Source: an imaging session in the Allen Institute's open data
# Fast and slow stillness among the inhibitory neurons of visual cortex

This mouse was supposed to be learning to report changes in a flashing grating. It reported none. It did not run either. For an hour it alternated between fidgeting on its wheel and sitting still, and the inhibitory neurons of its primary visual cortex showed that coming to rest happens in stages.

Within a second of the last movement, each flash began to leave an echo, an extra beat of activity with nothing on the screen to match it. Within a few seconds, most of the inhibitory cells had gone quiet. Only then did a small group, about one cell in twenty, start to climb, levelling off some 20 seconds into a still spell. Throughout, the circuit went on signalling the changes that the animal left unanswered.

## The cells and the experiment

Cortical inhibitory neurons fall into a few families. Parvalbumin cells restrain the cell bodies of excitatory neurons, and somatostatin cells restrain their dendrites. VIP cells mainly inhibit other inhibitory cells. Neurogliaform cells, common near the surface, spread a slow, diffuse inhibition. Here the calcium indicator jGCaMP8s was targeted to all of them together, so any assignment of a cell to a family below is a guess.

Eight planes, each 400 µm across and lying 48 to 312 µm below the surface, were imaged about 11 times a second. They held 584 distinct cells. I call the 310 cells down to 170 µm shallow, corresponding roughly to layer 1 and upper layer 2/3. The 274 cells below them are deep. Activity is given as percent change in fluorescence (ΔF/F), corrected for the glow of the surrounding axons and dendrites, the neuropil.

The head-fixed mouse, a four-month-old male, was at an early stage of training. A grating appeared for 250 ms every 750 ms, 4,797 times in all. After ten or more showings it turned by 90 degrees, and a prompt lick would have earned water. The mouse, which licked only 127 times all hour, missed all 316 such chances. Another 36 changes came with a free drop, and it licked within three seconds of 24 of them.

Its net travel on the wheel was 1.6 metres. It was restless for 55% of the hour, meaning that the wheel moved for more than about a third of the surrounding ten seconds. It was still, with the wheel moving less than 15% of that time, for 30% of the hour. Stillness grew from 9% of the first twenty minutes to 44% of the last twenty, and included nine long spells of about one to four minutes, broken by occasional twitches. No pupil or brain-wave record was available, so I cannot say whether the mouse dozed.

## Fidgeting is enough to recruit four cells in five

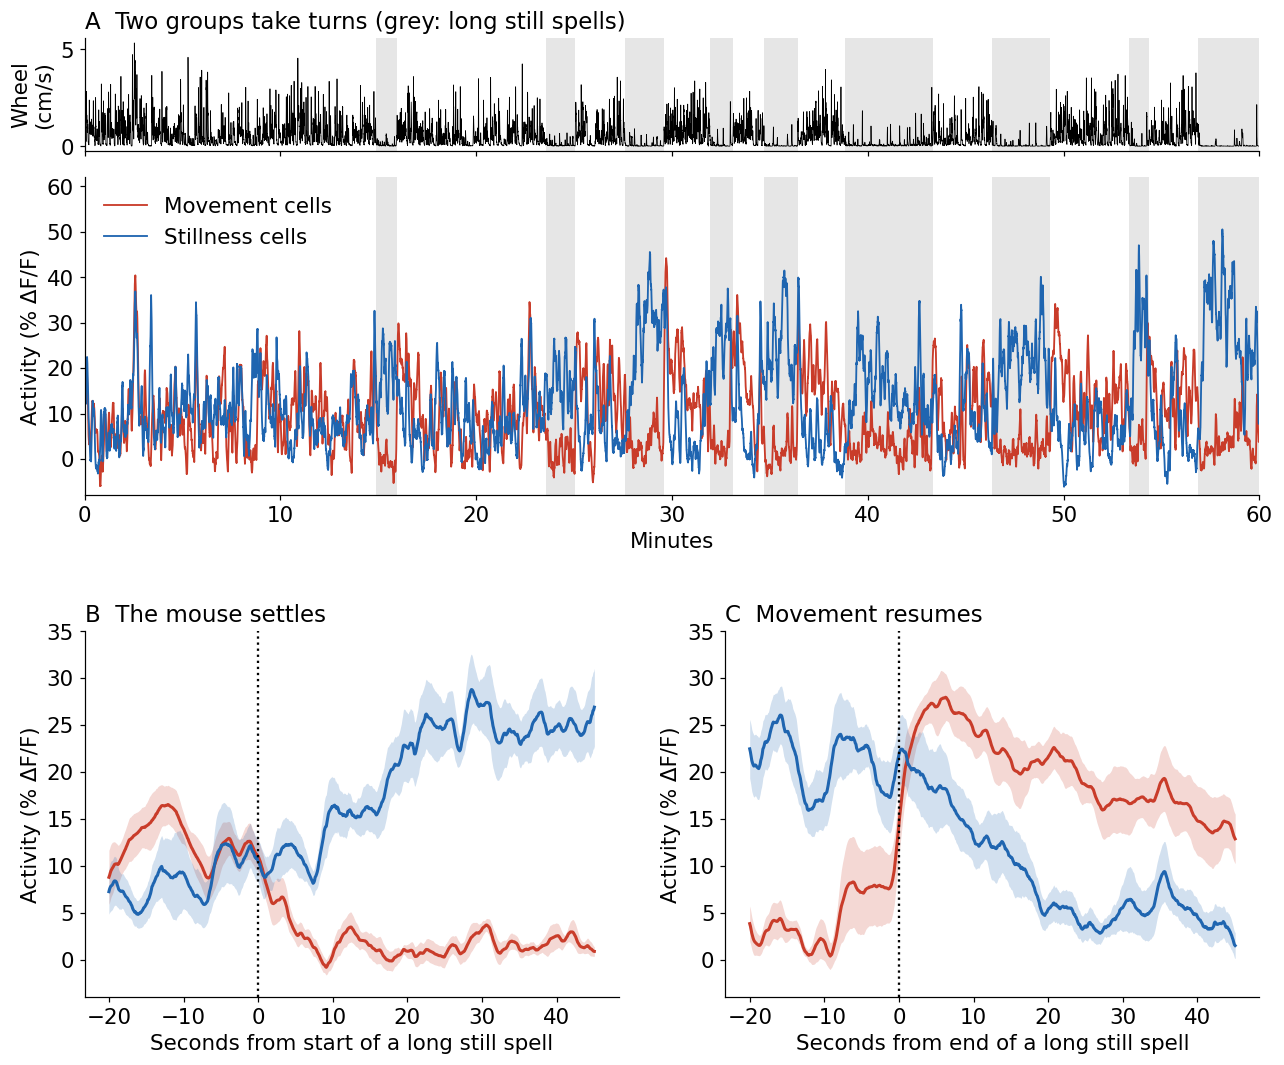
*Red: cells more active when the mouse is restless. Blue: cells more active when it is still. Bands show standard errors across nine still spells (B) and eight returns to movement (C).*

Wheel movements averaging less than 1 cm/s went with a large shift in the circuit. Of the 584 cells, 459 (79%) were reliably more active during restlessness than during stillness. The population averaged 12% ΔF/F in one state and 4% in the other. A typical cell in this majority gained about 9 points, roughly four times a typical flash response.

These movement cells followed the body closely. They averaged 16% while the wheel moved, 8% between half a second and a second after it stopped, and 2% after two to four seconds. Part of that delay is simply calcium clearing.

Movement of the brain through the focal plane is an unlikely cause. It would tend to brighten a cell in one plane while dimming it in the next, yet 55 of 57 cells seen in two neighbouring planes changed in the same direction in both.

Free water raised activity in 218 cells, whether or not the mouse licked. The drop also made the mouse twitch, and the twitch could account for half to three-quarters of the rise, so this is weak evidence for a reward signal as such.

Running is known to recruit many cortical interneurons, partly through acetylcholine. This session shows a broad recruitment without running. The likely drive is the arousal and motor-related input that accompanies even small movements.

## A small ensemble builds up during stillness

Forty-eight cells did the opposite. For 21 of them, mostly deep, the reversal depended on the neuropil correction, and I set those aside. The other 27 were brighter in stillness even in their raw fluorescence, while the tissue around them was dimmer. Nineteen of these stillness cells were shallow.

They were not a mirror image of the majority, because short pauses did not raise them. They averaged 9% just before a long still spell and only 11% at 5 to 10 seconds into it, when the majority had already gone quiet. They reached 16% at 10 to 15 seconds and levelled off near 25% after about 20 seconds. They rose in all nine spells, so this was not slow drift. When the 27 most stillness-preferring cells were picked from the first half-hour alone, 26 kept the preference in the second.

They were also slow to let go. An isolated twitch within a spell drew a brief burst and then lowered them only from 23% to 19%. When sustained movement returned, the majority rose within one or two seconds, but the stillness cells took 15 to 20 seconds to sink to 7%. They fell after all eight returns. For about ten seconds, both groups were active together.

Although scattered across the field, these cells fluctuated together. Within still periods, and with the majority's shared signal removed, their average pairwise correlation was 0.33, and 0.52 among the shallow ones. Random cells from the same depths gave 0.01.

They were not pure rest cells, however. During the strongest 1% of the majority's surges, they too were high, at 28%.

Other work offers candidates. Bugeon and colleagues (2022, Nature) found that certain parvalbumin, somatostatin, neurogliaform and superficial VIP subtypes are most active in resting, synchronized states, and that rest-preferring subtypes express more inhibitory acetylcholine receptors. My guess is that the stillness cells are held down by a neuromodulator that builds up and clears over many seconds, while sharing fast excitation with their neighbours. That would explain the slow climb, the slow fall and the burst with a twitch.

## Flashes drive the deep cells most

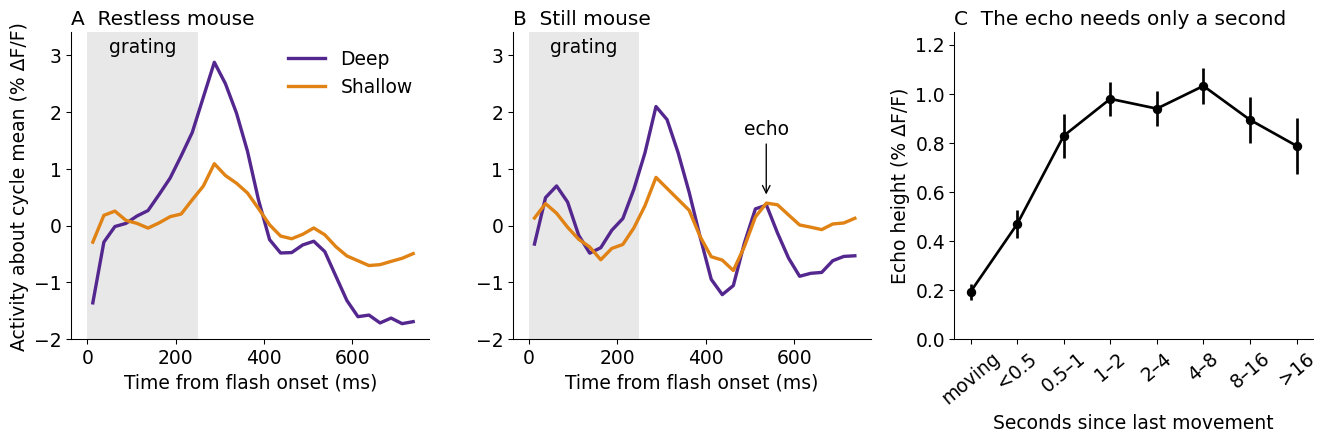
*A and B: the average course of a repeated flash across all deep and all shallow cells. C: the height of the third beat above its flanks, with standard errors.*

Nearly all cells (92%) followed the flash cycle in some way. A repeated grating excited 362 of them, comprising 79% of the deep cells but only 47% of the shallow ones. Their median response was about 2% ΔF/F, and the population peaked near 290 ms, just after the grating vanished. The depth gradient fits the usual flow of visual input, which enters mainly through layer 4 and spreads upward. It could equally reflect the mix of families, since parvalbumin and somatostatin cells are scarce near the surface.

State shaped this response. The median excited cell rose 2.9% above its pre-flash level in the restless mouse and 1.0% in the still mouse, and 93% of excited cells rose more during restlessness. The difference built up while the grating was on. The final step, as it vanished, was about 1% in both states.

Another 82 cells dipped during the flash and recovered in the grey interval. They made up 18% of shallow cells and 9% of deep ones. VIP cells behave this way toward familiar images in trained mice (Garrett and colleagues, 2020, eLife). However, only 18 of the 82 dipped in raw fluorescence, where the brightening neuropil works against any dip. Suppression is present, but its extent is uncertain.

## In a still mouse, each flash echoes

In the restless mouse, the deep cells rose through the flash to one dominant peak and then declined. In the still mouse the population beat three times, at about 50, 290 and 535 ms, on a clock that may read a few tens of milliseconds early. The first two beats follow the appearance and disappearance of the grating. The third arrives when the screen has been blank for more than a quarter of a second.

About a third of the cells showed this echo reliably in the still state, against one in nine in the restless state. The neuropil carried it too, so these shares may be generous. It appeared at every depth, with all four gratings and in every quarter of the session. The wheel showed no matching twitch, and stray light from the screen cannot produce a peak in mid-blank.

The echo was small, but it switched on quickly. It stood 0.2% above its flanks while the wheel moved, 0.8% between half a second and a second into a pause, and 1.0% after one to two seconds. Pauses longer than 16 seconds added nothing (0.8%). Even brief halts within a restless spell brought it out almost in full. The echo was therefore complete before the stillness cells had begun to rise, so their build-up is unlikely to be its cause.

Beats about 240 ms apart suggest a rhythm near 4 Hz. Visual stimuli are known to evoke oscillations of about 5 Hz in mouse visual cortex, especially once they are familiar (Gao, Lim and Chubykin, 2021, Journal of Neuroscience). That paper notes earlier reports that the oscillation is larger in immobile mice but remains strong during movement. Here, even small movements cut the echo to a fifth.

A plausible mechanism is a cycle of inhibition and rebound in the cortex or its loop with the thalamus, which the steady drive accompanying movement damps out. The stimulus may help, since its onset and offset fall one beat apart. But only one unprompted beat fits before the next flash, and activity not locked to the flashes showed no clear 4 Hz peak. A single delayed rebound from the grating's disappearance would fit the data too.

## Unanswered changes come in two waves

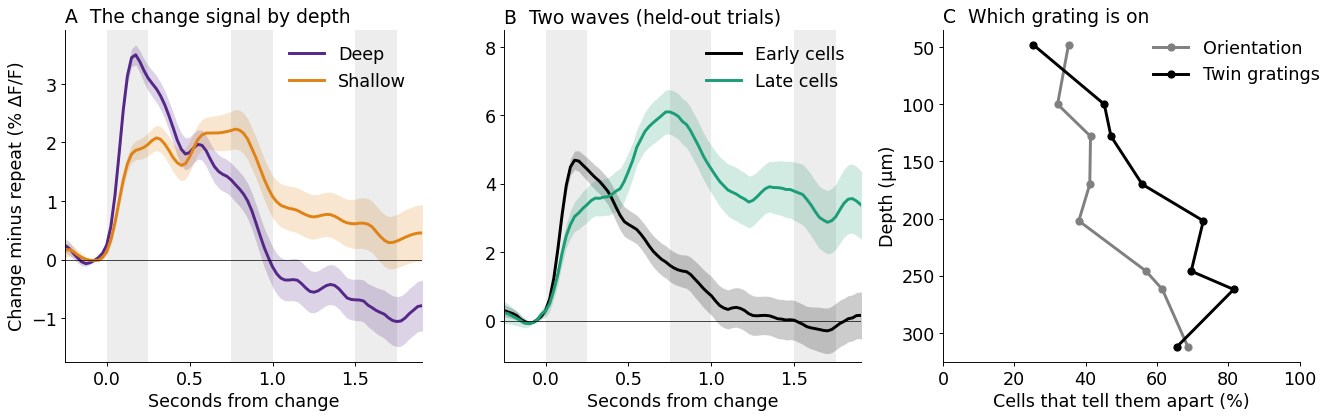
*A: extra activity after a change, relative to later repeats of the same grating. Grey bars are flashes. B: early and late cells, chosen on half the changes and shown on the other half. C: the share of cells that distinguish the two orientations, or the twins in at least one of two same-orientation pairs.*

The mouse's failure was not a failure of its visual cortex to register the change. Across 313 changes free of water and licking, 338 cells (58%) responded more to the new grating than to later repeats of it, and only seven responded less. Flash-excited cells averaged 5.2% on a change and 2.3% on a repeat. Sham changes, in which the grating stayed the same, gave 2.5%. The excess was gone by the third showing.

The population distinguished a single change from the flash before it with 92% accuracy on held-out trials, where chance is 50%. Accuracy was 94% during restlessness and 88% during stillness. The response at least doubled even when the wheel was motionless, and the excess was as large in the last quarter of the session as in the first.

Its timing depended on depth. Deep cells gave a sharp burst that peaked at about 0.18 seconds and was over by one second. Shallow cells started at nearly the same moment but rose less, and then added a second hump at about 0.55 to 0.85 seconds. Of 100 cells whose change signal was reliably stronger early, 81 were deep. Of 43 in which it was stronger late, 36 were shallow. On held-out trials, late cells peaked at about 0.73 seconds. Their second rise began in the blank interval and occurred without wheel movement. Twelve of those 43 were stillness cells, where about two would be expected by chance.

The early wave probably reflects fresh input, as a new orientation reaches excitatory cells and synapses that have not adapted. That would require no expectation or learning. The late wave might be feedback or a small pulse of arousal reaching the upper layers. Slower calcium handling could prolong a response in these cells, but would not easily create a second rise.

## The cells tell twin gratings apart

The four gratings formed two pairs of twins, at 0 and 180 degrees and at 90 and 270 degrees. Twins share an orientation and should differ only in where their light and dark bars fall. Inhibitory cells are generally broadly tuned, and these were too: 82% of flash-excited cells rose to all four gratings.

Yet bar position seemed to matter about as much as orientation. In all, 271 cells (46%) distinguished the two orientations, while 35% distinguished one pair of twins and 42% the other. The differences were of similar size, about 2% ΔF/F in the typical cell. At least one pair was told apart by 333 cells (57%), comprising 72% of deep cells and 44% of shallow ones.

Together, the cells identified which of the four gratings was showing on 98% of held-out flashes. That figure includes activity carried over from earlier repeats. The rise on a single flash alone gave 68%, where chance is about 25%.

The neuropil suggests why. Its overall brightness distinguished twins around 467 cells, nearly always favouring the same twin, but rarely distinguished orientations. In the published version of this task each bar is about 12 degrees wide, so a small patch of cortex may look mostly at one bright or one dark bar. Cells that pool their neighbours would average away orientation, which is intermingled in mouse cortex, while keeping a preference for bar position. This is an inference, since the images were not available, and the cells' own preferences were more mixed than the neuropil's.

## When the flashes stop, the shallow cells surge

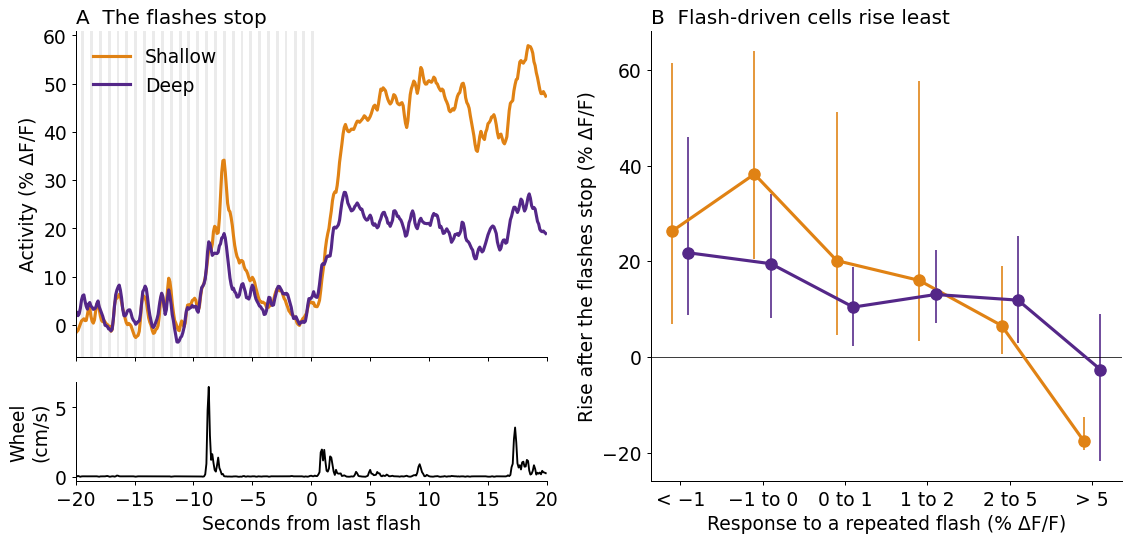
*A: the final flashes, in grey, and the 20 seconds after them. B: median rise and interquartile range, with cells grouped by their response to a repeated flash.*

From an average of 7% in the task's final minute, the shallow cells rose to 45% over the period 3 to 16 seconds after the last flash. This matched their best stretch of the same length in the whole hour (43%), which came as movement ended a long still spell. The topmost plane reached 61% and the stillness cells 55%, whereas the deep cells went from 6% to 20%. The rise was half complete at 1.8 seconds and lasted until recording stopped, at 20 seconds.

Here the link with movement broke. The mouse twitched as the surge began, but for the next 14 seconds moved little more than in its still spells. A larger jerk nine seconds earlier, with the flashes still running, had lifted the cells for only a few seconds.

Cells that responded more to flashes tended to surge less (rank correlation −0.38), among both shallow and deep cells. Flash-suppressed cells gained a median of 31 points and flash-excited cells gained 9.

One reading is that the flashes had been holding the shallow cells down all hour, through inhibition from visually driven neighbours. It would fit the ramping of VIP cells when an expected image is omitted (Garrett and colleagues, 2020). A similar pattern across cells was present in the 20 seconds before the first flash (correlation 0.64), although the mouse was moving then, and the shallow cells stayed high for ten seconds after the flashes began. The pattern also resembled that of ordinary returns to movement (0.51), which likewise favoured the cells least driven by flashes (−0.31). This was a single event, and a mouse startled into motionless alertness by the end of the task could have produced much of it.

## What the hour suggests

In this one mouse, inhibitory cells divided their work roughly by depth. Deep cells carried more of the stimulus, its identity and its sudden changes. Shallow cells carried more of what followed, including the late wave after a change, the slow build-up during rest and the surge at the end. Because some of these cells inhibit other inhibitory cells, more activity among them need not mean more inhibition of excitatory neurons, which were not recorded.

Stillness was also more than one condition. Five to ten seconds into a still spell, and again half a minute in, the wheel was nearly motionless, the echo present and most cells quiet. The stillness cells were about twice as active at the later time, so the circuit held a trace of recent movement that took some 20 seconds to fade.

